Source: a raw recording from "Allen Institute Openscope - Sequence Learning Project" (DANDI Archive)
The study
Head-fixed mice on a running wheel passively watch three 2 s natural movie clips (A, B, C) while a multi-plane two-photon microscope images four visual cortical areas at two depths each. Random-order sessions come before and after training with the fixed sequence A-B-C. The study asks whether cortical neurons come to predict a learned sequence, and whether this is common to several areas.

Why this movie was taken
It is one of many recordings, not chosen for what it shows. It is a random-order session with grey screens, after 3 recorded training sessions, 1 min in. Awake male mouse 684475 (108 days, Cux2-CreERT2;Camk2a-tTA;Ai93), posteromedial visual cortex (PM), 271 µm deep. GCaMP6f in upper-layer excitatory neurons brightens when a cell fires. Left: fluorescence. Right: dF/F against each pixel's median in this clip, black 0% to white +34%; flickering speckle is noise. 142 frames, 0 to 59.25 s, about 0.42 s apart, each averaging 4 raw frames, so fast events are blurred. Pixels 1.21 µm. Stimuli run back to back; grey starts at 0.7, 10.7, 14.7, 26.8, 28.8, 30.8, 38.8, 42.8 and 56.8 s. Recorded running speed is 0 throughout. Motion-corrected by the authors.

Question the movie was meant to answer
Which cells, if any, change brightness, when, and does this relate to the clips or grey screen?

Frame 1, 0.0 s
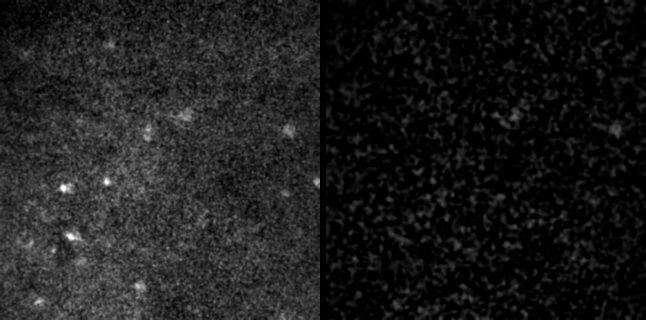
These are excitatory neurons in the upper layers of the mouse's posteromedial visual cortex (PM), a higher area that in other work receives input from primary visual cortex and exchanges signals with neighbouring areas. When such a cell spikes, voltage-gated channels admit calcium, which binds GCaMP6f and brightens it; the signal then fades over several hundred milliseconds as calcium is pumped out. Each bright patch therefore reports recent firing added to a resting glow set by expression level and basal calcium. At 271 µm, the plane probably lies in deep layer 2/3 or near layer 4, and the haze between cells is largely neuropil and out-of-focus fluorescence. The experiment asks whether these neurons follow the clips, the grey screen or a learned order; here the order is random, so this minute alone cannot isolate prediction.

The network is now mostly quiet, with a clip on screen until grey begins at 0.7 s and the mouse stationary. About a dozen somata or processes stand out, yet the brightest sit near their own medians, so their glow probably reflects baseline rather than a burst. Only two cells, one above the centre and one toward the same side's edge, appear weakly elevated, perhaps from modest or fading activity; neither can yet be tied to the clip.

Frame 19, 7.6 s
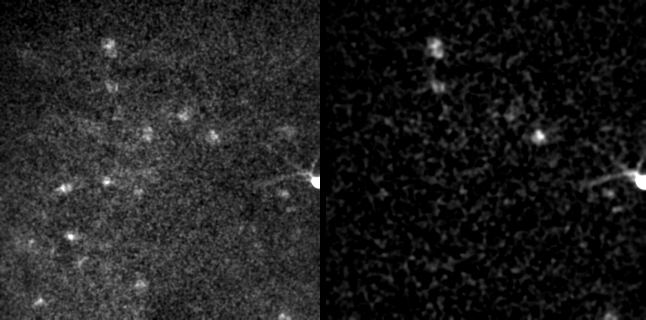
The network answers the move from grey to clips with sparse, brief firing by small sets of neurons, while the haze between cells rises faintly. Grey is not silent: the cell above the centre, weakly elevated at the start, brightens moderately at 1.7 s, 1 s into grey. As clip C begins at 2.7 s, three cells then fire strongly in succession, at 2.9, 3.4 and 3.8 s, and one farther up weakly; the first already rises faintly at 2.5 s. By 5.0 s they are back near baseline, as expected for GCaMP6f after a short burst, though a small neuron near the field edge has a brief event at 4.6 s, as clip A begins.

Now clip C runs for the second time (from 6.7 s), and a largely new set is active. A neuron cut off by the field edge lights up from 7.1 s with its dendrites, probably because a burst of spikes back-propagates and opens dendritic calcium channels. A central cell and two upper ones join it. Only one upper cell, the weak responder of 3.8 s, fires about 1 s into both presentations, so most of this firing is not a fixed answer to the clip.

The haze rises by about 1% at 3.4 and 7.6 s, 0.7 to 0.9 s after both C onsets, which could be visually driven neuropil input. Steady neighbours argue against tissue movement.

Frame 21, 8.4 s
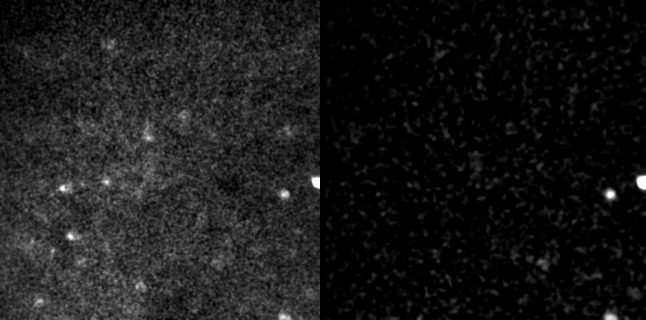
Activity passes from one small set of neurons to another within the same presentation of clip C, which runs to about 8.7 s. The central cell is back near baseline by 8.0 s and the two upper cells by 8.4 s, as brief transients decay. A neuron at the lower field edge peaks around 8.0 s and is already fading. The small cell beside the edge neuron, which had flickered at 7.1 s and then dimmed, brightens sharply by 8.4 s, probably from a new burst.

The edge neuron's soma stays bright while its dendrites lose their signal within about 0.4 s. Thin dendrites have more membrane per volume, so they probably clear calcium faster; the soma may also still be firing, and because it exceeds the display ceiling its own decline could be hidden.

Staggered responses would suit neurons tuned to different moments of a changing scene. But the same clip, shown from 2.7 s, did not recruit the edge, central or lower-edge cells, so any such tuning is unreliable from trial to trial, and spontaneous firing remains possible.

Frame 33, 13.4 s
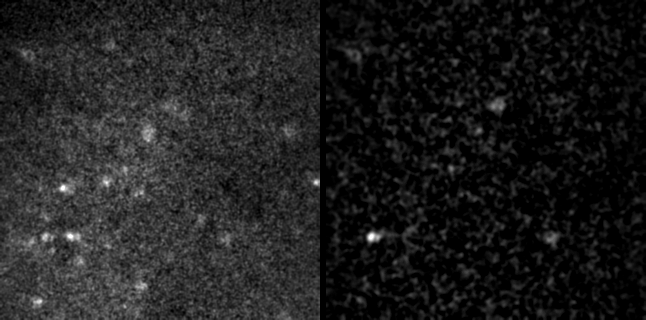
The neurons keep firing in small, changing groups, and some of this activity ignores the switch between clip and grey. The edge neuron stays strongly bright from clip C through clip A until 10.9 s, then fades through 11.3 and 11.8 s to near baseline at 12.2 to 12.6 s, during grey. More than 3 s is long for one brief GCaMP6f transient, so repeated firing probably kept calcium high, although a very large burst would also clear slowly. Its decline from about 0.5 s into grey could mean lost visual drive, or chance.

Its small neighbour quiets by 9.2 s, rises faintly at 10.9 s and is strongly bright at 11.3 s, about 0.6 s into grey. A small, elongated structure near the upper edge rises at the same time and peaks at 11.8 s; both then fade slowly. The neighbour therefore does not need a clip to fire, which weakens simple clip tuning; an offset response or spontaneous spiking would fit.

As clip B starts at 12.7 s, a cell above the centre is weakly to moderately active. By 13.4 s a different cell, beside a steadily bright one, is strongly active, with another weakly elevated, and the field-wide haze is again slightly raised 0.7 s into the clip.

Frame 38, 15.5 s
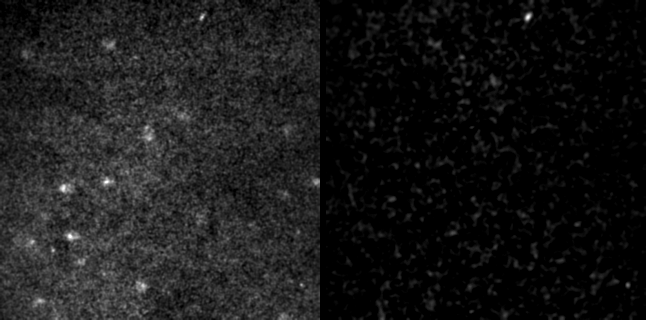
The neurons fall nearly silent as clip B ends, and a structure already seen in the last grey period becomes active in this one. The cell beside the steadily bright one has lost about half its signal by 13.9 s and fades further by 14.3 s, the decay expected after a brief burst. It rises again, more weakly, at 14.7 s and is gone by 15.1 s. A few further spikes would explain this, but the rise coincides with the switch to grey, so an offset response cannot be excluded. One central cell is faintly elevated only at 14.3 s.

About 0.8 s into grey, the small, elongated structure near the upper edge brightens sharply after a faint start at 15.1 s. It is smaller than the somata, so it is probably a dendrite or the tip of a cell mostly outside the plane. This is the same structure that rose 0.6 s into the previous grey, after a different clip (A then, B now). Two events at similar delays after grey onset make an offset or grey-preferring response more plausible, though two coincidences can still be chance. The edge neuron's neighbour, which also fired in the last grey, stays dark here.

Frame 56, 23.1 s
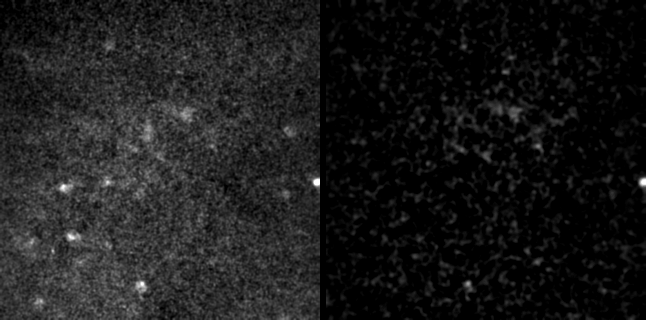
With clips back on screen from 16.8 s, PM neurons again fire in sparse succession. The structure that lit up during grey has nearly faded by 16.8 s, as expected after a short event. The strongest early response comes at 18.5 s, late in clip A: the central neuron that fired at 7.6 s jumps from baseline to above the display ceiling within one frame, probably a tight burst, and decays by 19.3 s. The neuron at the lower edge joins moderately at 18.5 s, and another near that edge from 18.9 to 19.7 s.

A neuron below and right of centre then brightens moderately by 20.6 s and strongly by 21.9 s, bridging the change from clip B to C at 20.8 s, before returning to baseline by 23.1 s. That growing signal probably reflects added spikes. The same cell fired 1.1 s into the first clip C, the delay of its present peak, but not in the second, so a C preference is only weakly supported.

The edge neuron fires two separate bursts, first seen at 20.2 s and peaking near 21.0 s, then again at 22.7 s and already fading now. They begin late in clip B and around the onset of another clip C, so they share no fixed latency. The haze rises slightly 0.8 s into clip A and 0.6 s into clip C; the faint patch above the centre now may be out-of-focus dendrites, but is close to noise.

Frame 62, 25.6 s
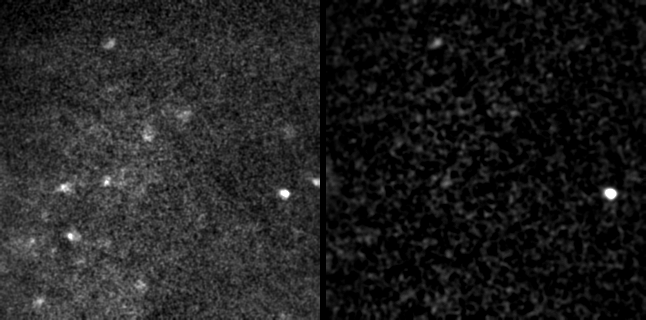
Firing passes from the neuron at the field edge to a small neuron just inward from it. The edge cell's second event is already dimmer at 23.5 s and near baseline by 24.0 s, as expected once spiking stops and calcium is cleared.

The neighbour is weakly active at 24.4 s, builds through 24.8 and 25.2 s, then jumps to strongly bright at 25.6 s. GCaMP6f rises within a few hundred milliseconds of a burst, so this growth over more than 1 s probably reflects accumulating spikes followed by a stronger burst. The rise begins just before the change from clip C to B at 24.8 s, so that change did not start it, but the jump about 0.8 s into the new clip could be visually driven.

A cell near the upper edge rises modestly from 25.2 s. The haze between cells, at its lowest around 24.4 s, climbs across the whole field by about 2.5% of its brightness to a high point now. It rose at a similar delay into several earlier clips, which makes a shared, visually driven input to the neuropil more plausible than noise, although light from the screen could add to it.

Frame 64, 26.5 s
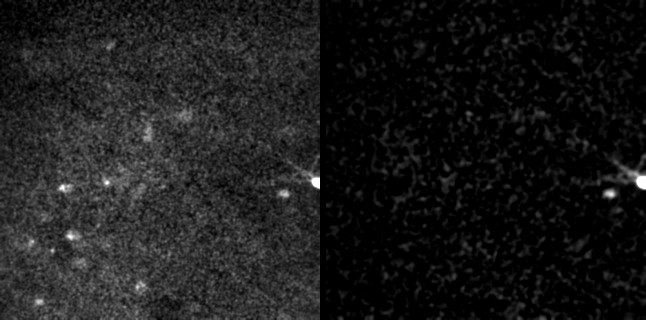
Firing passes back to the neuron at the field edge, which fires its strongest burst since 7.6 s. Its soma is strongly bright by 26.1 s with dendrites only faintly visible; by 26.5 s several branches fanning out from it are clearly lit. Because these dendrites lost their signal within about 0.4 s earlier, their growing brightness probably means spikes were still arriving and back-propagating just before this frame. Local synaptic input could add to that calcium.

The small neighbour declines through 26.1 s and is dimmer but not yet at baseline, as expected for calcium clearing after its burst. Here it peaked before the edge cell, the reverse of 7.6 to 8.4 s, so the two keep no fixed order.

The edge cell's rise comes about 1.4 s into the clip, another different latency, so clip onset alone does not explain it; scene content or spontaneous firing could. The cell near the upper edge has faded, and a dim cell above the centre rises weakly only at 26.1 s.

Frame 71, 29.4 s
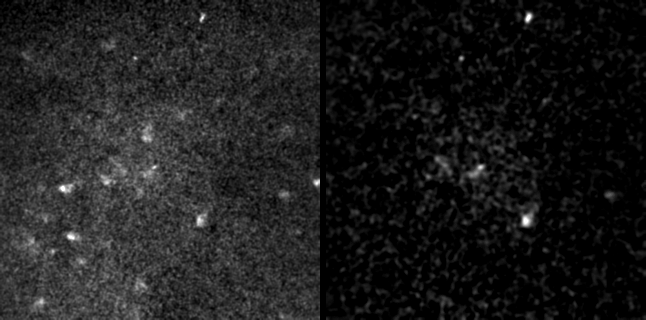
The PM neurons keep firing without a clip: grey has run since 26.8 s, with the 28.8 s onset apparently just more grey. The edge neuron stays bright past the clip's end and re-brightens at 27.7 s with a faint trace of dendrite, probably from added spikes, before nearing baseline by 29.0 s. This weakens the earlier suggestion that grey removes its drive. Its small neighbour is dark by 27.7 s and only weakly active again now.

A neuron below and right of centre and the small elongated structure near the upper edge both start faintly at 29.0 s and are strongly bright now. This is the third time that structure has become active, each time in grey and not yet in a clip, so it may prefer grey. Its delay differs, however: with this grey already about 2.6 s old, a response to the clip's end is unlikely here, and spontaneous or internally driven activity fits better.

A small central structure brightens amid a local diffuse haze, consistent with a shared burst of neuropil input or out-of-focus dendrites. The steadily bright cells around it keep their resting glow, so a depth shift is unlikely.

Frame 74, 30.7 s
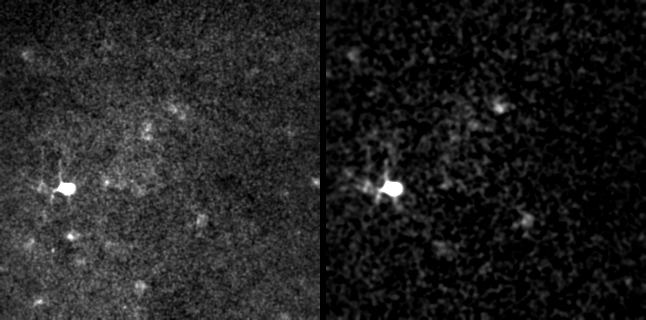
A neuron on the far side of the field from the edge cell fires what is probably a strong burst, although grey has been on screen for nearly 4 s. It has only its resting glow through 30.3 s, then within one frame its soma exceeds the display ceiling and several processes light up around it. The jump suggests a tight volley of spikes, with calcium entering dendrites as spikes back-propagate. Because the plane is probably roughly parallel to the cortical surface, these are likely basal dendrites. The next grey onset, at 30.8 s, brings no apparent visual change, so spontaneous or internally driven firing is likeliest.

The small structure near the upper edge fades by 30.3 s. The neuron below and right of centre falls sharply by 29.8 s but remains weakly elevated, perhaps from occasional further spikes. Another neuron above the centre becomes moderately active only now, and a cell just below it is weakly active from 30.3 s.

The central haze is weaker at 29.8 s, but the glow across the whole field then rises by nearly 1% as the burst occurs. With no clip to drive it, this suggests a shared, internally generated rise in network input, of which the burst may be one part.

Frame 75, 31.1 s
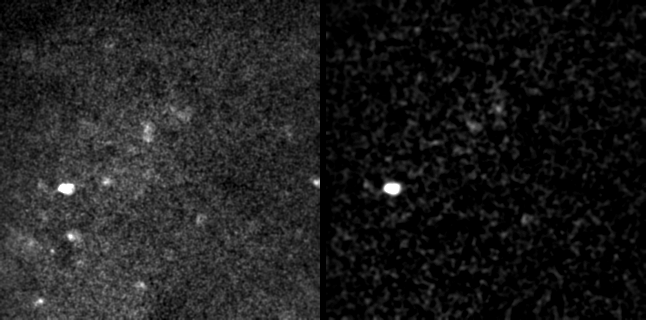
The strongly active neuron has probably ended its volley and is clearing calcium, dendrites first. Its soma still exceeds the display ceiling, but the bright area has shrunk, and the processes that were lit at 30.7 s are almost all back in the background 0.4 s later, with only a faint patch left beside the cell. The edge neuron lost its dendritic signal at this pace after 7.6 s, so a second cell now supports faster clearance from thin processes than from the bulkier soma. A few further spikes at the soma cannot be excluded, because saturation hides its true decline. Neighbouring steady cells keep their resting glow, which makes a depth shift an unlikely cause.

The neuron above the centre falls from moderate to weak, as expected after a few spikes, and the one below and right of centre is also fading. No new cell clearly joins in the 0.3 s after the 30.8 s mark, which fits continued grey bringing no new visual drive, though this is too early to exclude a delayed response.

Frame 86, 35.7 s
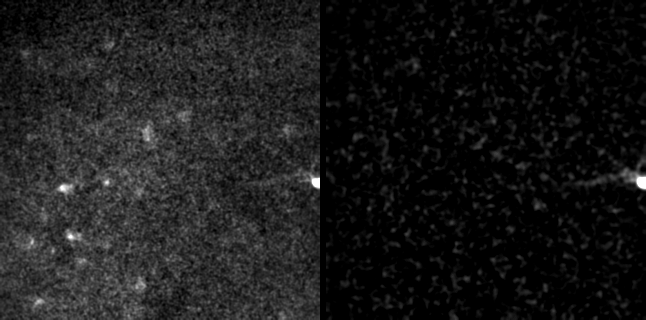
PM neurons stay active through the last seconds of grey, fall almost silent as clips return at about 32.8 s, and then the edge neuron fires a strong burst. In grey the far-side neuron dims most of the way by 31.5 s, then exceeds the display ceiling again at 31.9 to 32.4 s, so it fires a second volley, this time without clearly lit processes; it is at baseline by 34.0 s. A neuron above the centre, just below the one active at 30.7 s, builds up and is strongly bright at 31.9 to 32.4 s, joined by the one below and right of centre at 32.4 to 32.8 s. The small upper-edge structure also returns weakly at 32.4 s, again in grey. This is the densest coincident firing so far, without any clip, and a common internal drive would explain it.

Through the first clip, C, only a small cell at the field edge is weakly to moderately active, with an upper one faint. This transition brings less firing, not more, so a general onset response of the somata is unlikely here, though chance could explain the lull.

The edge neuron is at baseline at 35.3 s; by 35.7 s its soma is bright and a long dendrite is lit, probably by back-propagating spikes. That is about 0.9 s into clip A. At 7.1 s its burst began 0.4 s into clip C, so neither the clip nor the delay is shared.

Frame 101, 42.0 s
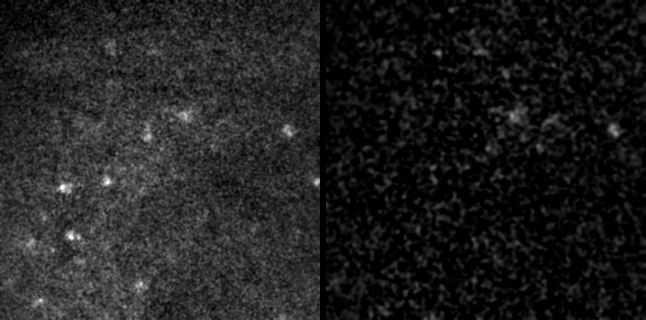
The edge neuron keeps firing across a clip change, and activity then passes to other cells as grey returns. Its dendrite dims by 36.6 s and lights up again at 37.0 s, just after clip A is repeated at 36.8 s, which suggests a second volley. By 37.8 s only its soma is bright, and this fades nearly to baseline by 39.5 s, 0.7 s into grey, then rises moderately again at 39.9 s before clearing by 41.6 s.

The central neuron right of centre starts at 36.1 s, late in the first clip A, stays strongly bright from 36.6 to about 38.2 s and is dark by 39.5 s. It also fired late in a clip A at 18.5 s, which hints at tuning, but not late in the A clips at 4.7 and 8.7 s. An upper cell is active from the 38.7 s frame, which straddles the 38.8 s grey onset, and again at 39.9 s.

The edge neuron's small neighbour rises at 39.1 s and is strongly bright by 39.5 s, about 0.7 s into grey, much as at 11.3 s. Both times the clip before grey was A. An offset response stays possible, but the cell was silent after the 14.7 s grey onset, which followed B.

With clip B back since 40.8 s, two upper cells are moderately to strongly active at 41.2 to 41.6 s, the edge-side one brightest at 41.6 s. The haze is raised across the field from 41.2 s to now, consistent with visually driven neuropil input.

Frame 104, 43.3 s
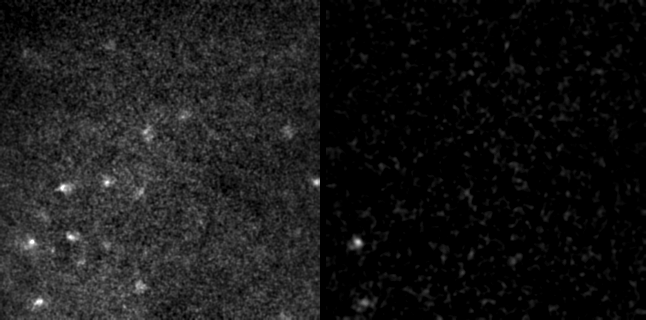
Activity passes within a second between three cells clustered near the lower corner of the field, each firing briefly. The first, at the field edge, is moderately active at 42.4 s, late in clip B, and has lost its signal by 42.9 s, as expected after a short burst. By then a second cell, further in, is strongly bright and a third, below it, moderately so. Both are already dimmer at 43.3 s, so their spiking has probably slowed or stopped.

These two rises first appear in the frame that begins about when grey does, at 42.8 s. Each frame averages about 0.4 s, long enough for a fast visual response and the indicator's rise, so an offset response, late clip content and spontaneous firing cannot be told apart from this one event.

The upper pair fades while the diffuse glow across the field falls by more than 1%. Less synaptic input to the neuropil once the clip ends would explain this, and most steadily bright cells keep their resting glow, so a depth shift is less likely.

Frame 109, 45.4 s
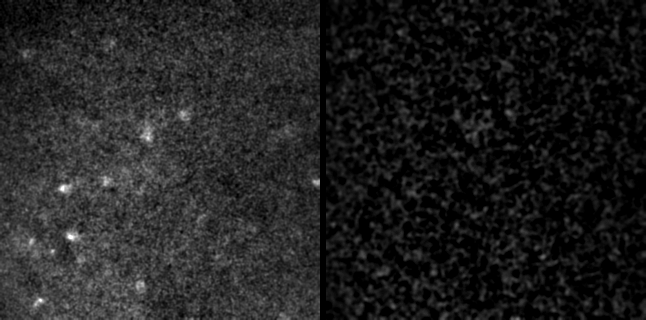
The neurons fall silent during grey, and the clip's return at 44.8 s has not yet recruited a clear burst, although the haze between cells rises sharply. The two remaining active cells near the lower corner lose their signal by 43.7 s. Clearance within one 0.4 s step is fast even for GCaMP6f, so their spiking had probably stopped. No cell fires distinctly through the rest of grey, so this grey onset, unlike some earlier ones, brings no response about 1 s later.

The glow across the field is at one of its lowest points at 43.7 s, recovers to its middle level during grey, then jumps by more than 1% now, about 0.6 s into clip B. Similar jumps came 0.6 to 0.9 s into several earlier clips, among them those at 6.7, 12.7, 16.8 and 24.8 s. That repeated delay suits shared, visually driven input to the neuropil, which in primary visual cortex responds to stimuli more reliably than single cells do [PMC5519560]. Light from the screen reaching the detector could contribute. The steadily bright cells mostly keep their glow, so a depth shift does not explain it.

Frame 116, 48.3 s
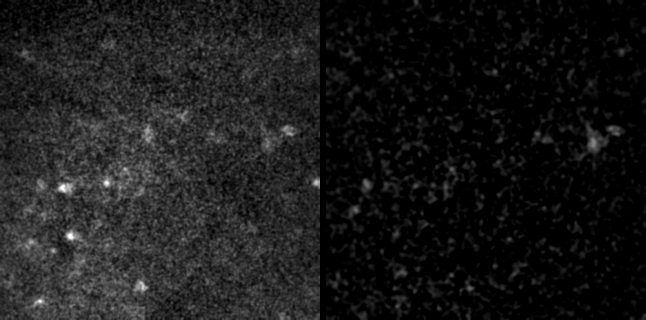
The neurons resume sparse, successive firing during the clips, with different cells active at different moments. The small cell below and right of centre is moderately active at 46.2 s, about 1.4 s into clip B, and back at baseline by 47.1 s, as expected after a few spikes.

About 0.7 s into clip A, at 47.5 s, a small neuron between the steadily bright cells jumps to strongly bright. It retains only a weak signal by 47.9 s and is near baseline now, so its burst was probably short. A neuron above the edge cell then brightens moderately at 47.9 s, and by 48.3 s a neighbouring patch is active beside it. That patch could be a second cell or a process, so shared input to two cells is only one possibility.

Staggered latencies suit tuning to different clip moments, but the neuron that fired at 47.5 s was silent during all earlier showings of clip A, so spontaneous firing remains at least as likely. The field-wide glow falls by 46.6 s, rises again briefly at 47.1 to 47.5 s and has now faded, while steady cells persist.

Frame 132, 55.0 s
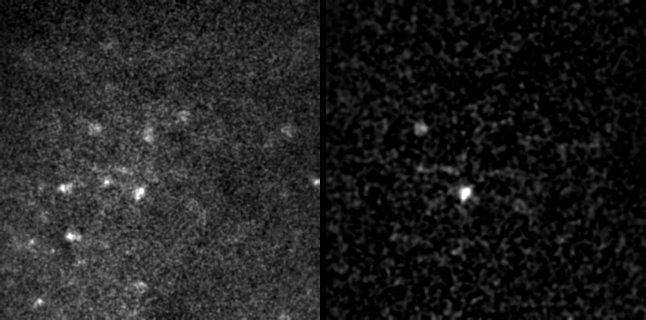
The network fires hard in a few neurons as one clip gives way to the next, goes quiet, then passes firing to others. At 48.7 s, within one frame of the change from clip A to B, a neuron near the lower edge goes from rest to far above the display ceiling, with several short processes lit around it. This is one of the two most intense events so far, probably a tight volley of spikes back-propagating into basal dendrites. The processes are dark by 49.2 s while the soma stays bright to about 50.0 s and is weak at 50.4 s. It fires a second burst at 50.8 s, as clip B starts again, but not at the third showing at 52.8 s, so an onset response is possible but not reliable.

The edge neuron is active from 49.2 s, with a short stretch of dendrite at 49.6 s, as it has been early in clips C and A, so it is not selective for one clip. The pair above it brightens again at 49.6 s, its members differing in relative brightness, which favours two structures. An upper cell is strongly bright at 50.0 s and again moderately at 51.3 s. The edge cell's small neighbour fires modestly at 51.7 s, and nearly all cells are quiet at 52.9 s.

The pair returns weakly at 53.8 s while one steadily bright cell brightens on its own, probably from its own firing. Now a central neuron is strongly active and an upper one moderately, about 0.2 s after clip C begins; the upper cell rises slightly earlier, so C did not start it.

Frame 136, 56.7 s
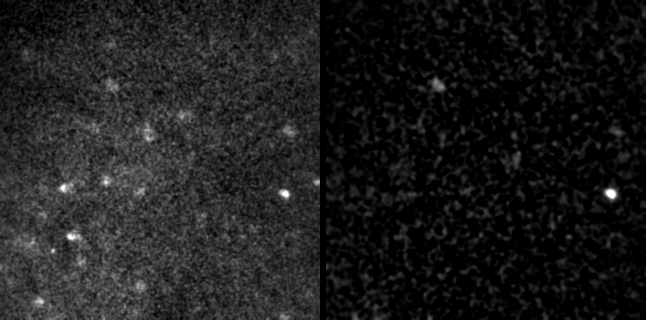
The neurons end this clip as they have behaved throughout: one small set quiets and other single cells take over. The central neuron has lost much of its signal by 55.5 s and is only weakly elevated from 55.9 s, so its burst had probably ended around 55.0 s. The upper neuron also dims by 55.5 s, then rises weakly at 56.3 s, perhaps from a few more spikes. The haze is raised from 55.0 to 55.9 s, early in clip C, as it was in several earlier clips.

Now the edge cell's inward neighbour goes from a barely detectable rise at 56.3 s to a strong signal within one frame, suggesting a tight burst. The edge neuron stays at its resting glow, so the two need not fire together. The burst appears about 1.9 s into clip C, in a frame that overlaps the 56.8 s grey onset. That is too early for the delay of about 0.6 s into grey seen at 11.3 s, and a faint start before grey would point to late clip content or spontaneous spiking, though that start is close to noise. Another upper cell becomes moderately active.

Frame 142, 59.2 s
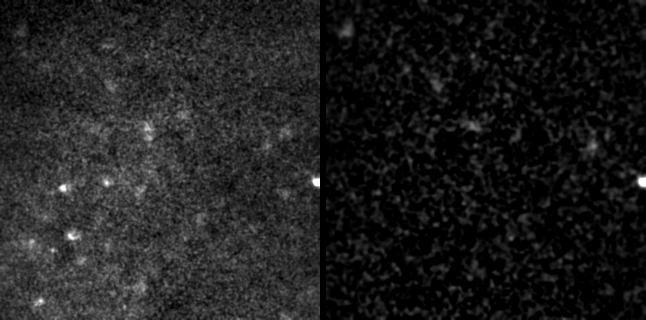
The edge neuron fires a strong burst during grey, after its small neighbour falls silent. The neighbour stays bright at 57.1 s but is at baseline by 57.6 s, when almost no cell is active. By 58.0 s, about 1.2 s into grey, the edge neuron's soma and a dendrite are lit. The dendrite fades by 58.4 s, but the soma keeps brightening to 58.8 s, with a faint dendritic trace then, so more spikes probably arrived.

Because this burst starts without a clip, it weakens the case that the edge cell needs clip content. The cell also re-brightened about 1 s into grey at 27.7 and 39.9 s, so an offset response is possible, but it stayed quiet after the 42.8 s grey onset. An upper cell rises again from 58.0 s and peaks moderately at 58.8 s, also starting in grey.

The return of clip A at 58.8 s adds only weak signals so far, with a slight rise in the haze that comes too close to the onset to be clearly visual. Over this minute the somata fire sparsely in clips and grey alike. The exceptions are the small upper-edge structure, whose clear events all began in grey, and the haze, which tends to rise within a second of clip onset. Averaging many repeats is needed to test both.

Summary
Excitatory neurons in upper-layer PM combine visual, local and internal input. When they spike, calcium enters and GCaMP6f brightens, then dims as calcium is cleared. The mouse stayed still while small, changing groups of cells fired over a mostly quiet network.

The edge neuron was most active, with signals starting at 7.1, 20.2, 22.7, 26.1, 35.7, 49.2 and 58.0 s; several lit its dendrites, and some lasted over 3 s, probably through repeated spiking. Its small inward neighbour was strongly active at 8.4, 11.3, 25.6, 39.5 and 56.7 s. The two most intense bursts came from other cells, each with lit processes: a far-side neuron at 30.7 s, deep in grey, with a second volley at 31.9 to 32.4 s, and a neuron near the lower edge at 48.7 s, with a second at 50.8 s. A central cell fired strongly at 7.6, 18.5 and 36.6 to 38.7 s. Near-silence came in grey and in clips, but in this mouse line even close-up imaging detects only about 40% of single spikes [PMC8060029], so silence means few bursts, not no spikes. Steadily bright cells held their glow and the field did not drift.

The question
The movie answers this partly. It shows which cells change and when, and that somatic firing overall follows neither stimulus: about two of the 24 cells followed were active in a presentation, whether of clip A, B, C or grey. The edge neuron started six of seven signals in clips, but clips filled about 70% of the minute, all three clips were involved, and its latencies ran from about 0 to 1.4 s. Its neighbour fired within 0.7 s of grey after both A-to-grey changes, but also during clips. The central cell's strongest firing came late in clip A at 18.5 and 36.6 s, but not in other showings.

Two signals do relate to the stimuli. The haze between cells rose by about 0.6% some 0.8 s after clips B and C began, hardly after A, and fell during grey. A small upper-edge structure began its clear events only in grey. With six to nine presentations of each stimulus, single-cell tuning cannot be settled, and random order alone cannot reveal learned prediction.

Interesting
1. The haze followed the clips better than the cells did. Neuropil pools many axons and dendrites, and in primary visual cortex it responds more reliably than somata [PMC5519560]. The stronger rise for B and C than for A recurred in the same field a day later, but not in a recording from another mouse and area. It also rose in grey near 30.7 s, without a clip. I am fairly confident of the timing, less of the cause, because screen light could leak into the detector. Imaging a patch without indicator would test this.

2. The upper-edge structure became active at 11.3, 15.1, 29.0 and 32.4 s, always in grey. It may belong to a cell driven by a blank screen or released when clips stop. Confidence is low: it was picked from two dozen candidates and was nearly inactive a day later. Averaging every grey period of the session would test it.

3. Dendrites lost signal within about 0.4 s while the soma stayed bright (edge neuron, 7.6 to 8.0 s; far-side neuron, 30.7 to 31.1 s; lower-edge neuron, 48.7 to 49.2 s). Thin processes may clear calcium faster because of their larger surface-to-volume ratio, which speeds decay in spines compared with dendrites [PMC2034355]. Weak dendritic signals would also sink into noise sooner, and somata saturated the display. Unsaturated traces and faster imaging would test it.

4. Calcium built over more than 1 s in the neighbour (24.4 to 25.6 s) but jumped within one frame in the far-side and lower-edge cells. This could mean accumulating spikes versus a tight burst. Confidence is moderate; unaveraged frames with spike inference, or cell-attached recording, would separate them.

